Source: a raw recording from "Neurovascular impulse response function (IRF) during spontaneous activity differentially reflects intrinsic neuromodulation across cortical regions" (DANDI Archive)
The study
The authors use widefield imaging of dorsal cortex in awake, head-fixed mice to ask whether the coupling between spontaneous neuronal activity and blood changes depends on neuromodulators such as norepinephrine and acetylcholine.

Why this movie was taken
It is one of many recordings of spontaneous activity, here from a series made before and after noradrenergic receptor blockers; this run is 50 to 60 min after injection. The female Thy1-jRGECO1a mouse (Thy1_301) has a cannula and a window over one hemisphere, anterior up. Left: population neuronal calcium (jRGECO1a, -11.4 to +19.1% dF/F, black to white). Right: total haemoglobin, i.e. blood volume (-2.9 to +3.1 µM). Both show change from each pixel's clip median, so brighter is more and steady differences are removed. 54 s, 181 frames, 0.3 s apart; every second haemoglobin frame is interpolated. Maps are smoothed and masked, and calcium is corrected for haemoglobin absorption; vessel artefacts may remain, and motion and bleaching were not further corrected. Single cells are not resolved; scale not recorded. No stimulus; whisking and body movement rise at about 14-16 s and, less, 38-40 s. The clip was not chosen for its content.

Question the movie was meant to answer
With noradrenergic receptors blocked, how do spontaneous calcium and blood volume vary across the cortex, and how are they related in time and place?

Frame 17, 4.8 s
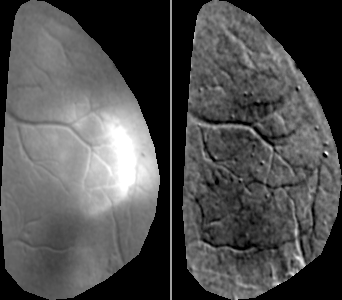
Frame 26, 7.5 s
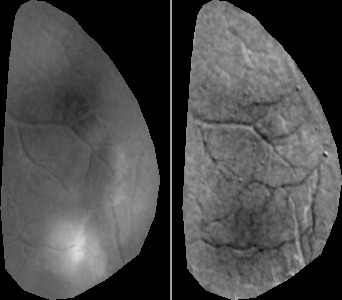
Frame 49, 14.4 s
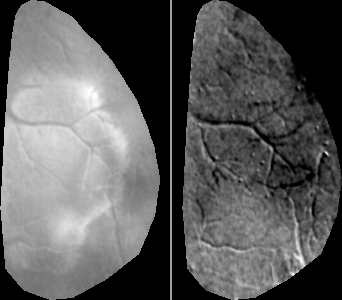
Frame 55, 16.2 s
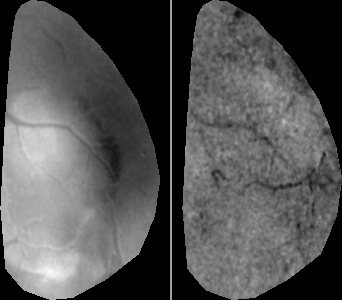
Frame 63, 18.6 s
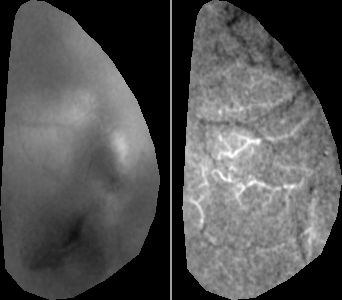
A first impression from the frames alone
Cortex shuts down in sharply bordered modules that go silent alone or in combination, in an awake mouse. Seen: the posterior wedge is dark alone at 1.5 and 25.5 s, the lateral arc nearly alone at 9.0 and 16.8 s, and the anterior patch alone at 46.2 s. At 27.6 s the anterior patch and arc go dark together, at 54.0 s the arc and strip, and at 31.8 s almost all of them. Borders recur in much the same places and look sharp despite light scatter. The arc also fires as a unit with a similar outline (4.8, 19.8, 36.0 s). Established: up/down states and local OFF periods occur in drowsy cortex and can be local. Inference: these may be area-locked OFF states, a local-sleep-like regime in which each area or its thalamic nucleus can drop out independently. Noradrenergic block might permit it, but this clip alone cannot show that.

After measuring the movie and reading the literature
Patches of mouse cortex dim together or separately
In a mouse given noradrenaline-receptor blockers, calcium signals in whisker-side, rear and front patches of cortex repeatedly dip, often one patch at a time, but similar borders and separate dips occur in its one drug-free clip with a third to half of the swing, and true silence was not shown.

Three things the claim needs were not shown: silence (no electrodes, no zero after median subtraction), area identity (no atlas), and a drug effect (no arousal-matched baseline).

What is seen is real. At 8 of 8 times named by the reader the named patches were in their own lowest 20%, and 4 of 5 'alone' frames held. At 25.5 s the wedge was at its 4th percentile while the arc was at its 92nd. With three merged modules, exactly one was low in 50 of 77 dip frames, 51 of 77 in another blocker run of this mouse, and 39 of 67 in its one baseline clip. That is fewer than independence predicts (69), so the modules are partly coupled.

Blood backs the arc: volume falls 1.2-1.8 uM within 1.5-2.4 s of a dip, with no same-moment relation. It does not back the wedge and strip, whose relation does not beat chance, and is weaker in the other run.

Borders recur in 3 of 3 clips of this mouse (0.83 and 0.63 against nulls near 0.2). Bright bursts share them, though that comparison shares a normalisation. The outlines thus look like a standing map of this cortex rather than something made by shutting down. I did not measure this in other mice.

Sharpness is overstated. Edges span 18-39 px, the arc's lateral serrated edge is mostly signal gain, and 21 of 181 frames are clipped in the arc. Wedge and strip are one unit; the anterior patch travels with medial cortex. Two-level tests depend on scale and are inconclusive. Sampling at 0.3 s cannot resolve classical OFF periods.

What differs most after blocker is depth: 41% and 35% of frames had large deep dips against 3% at baseline. Cause is untested. This mouse had a small pupil and moved little, but the second blocked mouse had equal depth and asymmetry at median pupils of 8 and 25, which speaks against arousal alone. Single-module dips were somewhat commoner, and joint ones rarer, after blocker, which favours the first reader; coexisting dark and bright patches were rarer, which does not. My 'locally dark' fraction, equal in all clips, is too insensitive to decide. After 2 of 2 whisking bouts the arc fell for about two seconds, so some dips may follow activity elsewhere.

Nearest opened paper: PMC12632314, which says noradrenergic block triggers local OFF states in barrel cortex (primary not readable). What remains new is a many-area map in one mouse. The source abstract does not mention dips; its text was not found.

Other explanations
(a) Area-locked OFF states made more separable by noradrenergic block: 0.15. For: more single-module and fewer triple dips than in the one baseline clip, wider peak/trough asymmetry, log-scale mixtures in arc and strip. Against: baseline has the same borders and already 39 of 67 single-module frames; its arc gives the same log-scale mixture; modules co-vary beyond independence. Needs electrodes and matched baseline; neither could be run.
(b) Pauses after activity or competition between areas: 0.12. For: after 2 of 2 whisking bouts medial cortex rises about 19% and the arc falls to -9.4% and -11.6% for about 2 s. Against: the arc also falls at 9-10 and 30-32 s without a bout. Two bouts are too few to test.
(c) Optical or processing artefact as the main cause: 0.08. Shown for the arc's lateral and serrated outline. Against for arc dips: delayed blood fall and near-zero lag-0 relation in the main clip. Less excluded for posterior dips, which lack blood support.

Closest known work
NEAREST OPENED: PMC12632314 (passages). It states that blocking noradrenergic transmission during wakefulness suffices to trigger local OFF states in barrel cortex, citing Constantinople & Bruno 2011 (PMC3069934; tried, not in the open collection). Same: blocker, awake animal, probable whisker cortex. Different: there OFF states by electrophysiology, here calcium dips over many areas. LEFT AS NEW: only the simultaneous map of dips over several patches in one mouse under blocker.
PMC4686423 (passages opened): local slow waves and OFF periods (mean 122 ms) on thalamic reticular activation, with local sleep described. Same: local silence. Different: induced, electrodes, far shorter.
PMC7758730 (passages opened): widefield low-frequency power rises with smaller pupil; state changes mainly global. Different: 3-6 Hz, no blocker.
PMC7179949 (passages opened): widefield activity decomposed into area-localised components. Same: area-patterned activity. Different: not about dips.
PMC7758068 (passages opened): head-fixed mice often sleep with eyes open. Same: state confound. Different: no mesoscale calcium.
PMC10089924 (passages opened): noradrenaline, prazosin and cortical state by LFP; the passages read show no maps of local dips.
PMC4712264, PMC5328594: openings only.

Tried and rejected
OFF test by mixture modelling: inconclusive, scale-dependent and clipped in the arc. Full independence: rejected by circular shifts. Blood contamination: unlikely for the arc, not settled for wedge and strip. First blood analysis was wrong by 10 px between panels; redone. A z contrast in a check returned nan; replaced in a check. Blocker-specific locality: I first called this rejected; the z<-1 area measure is too insensitive for that, so it is unsupported, not excluded. Not run: border maps in the other mice, a shift null for gradient maps, a statistical blocker-baseline test of module counts, arousal matching (baseline clip quiet only about 14-16 s), and all electrode or atlas tests.
EXCERPTING: one 54 s clip per run; calcium sampled every 0.3 s from 10 Hz, so OFF periods near 0.1 s cannot be resolved and a long trough may be a gap between bursts. Every second HbT frame is interpolated. Median subtraction removes the zero; smoothing and light scatter widen edges; black clipping sharpens the arc's look; a fixed gain pattern can make outlines recur. These can produce 'sharp' and 'silent' but not the opposite signs of arc and wedge at 25.5 s.

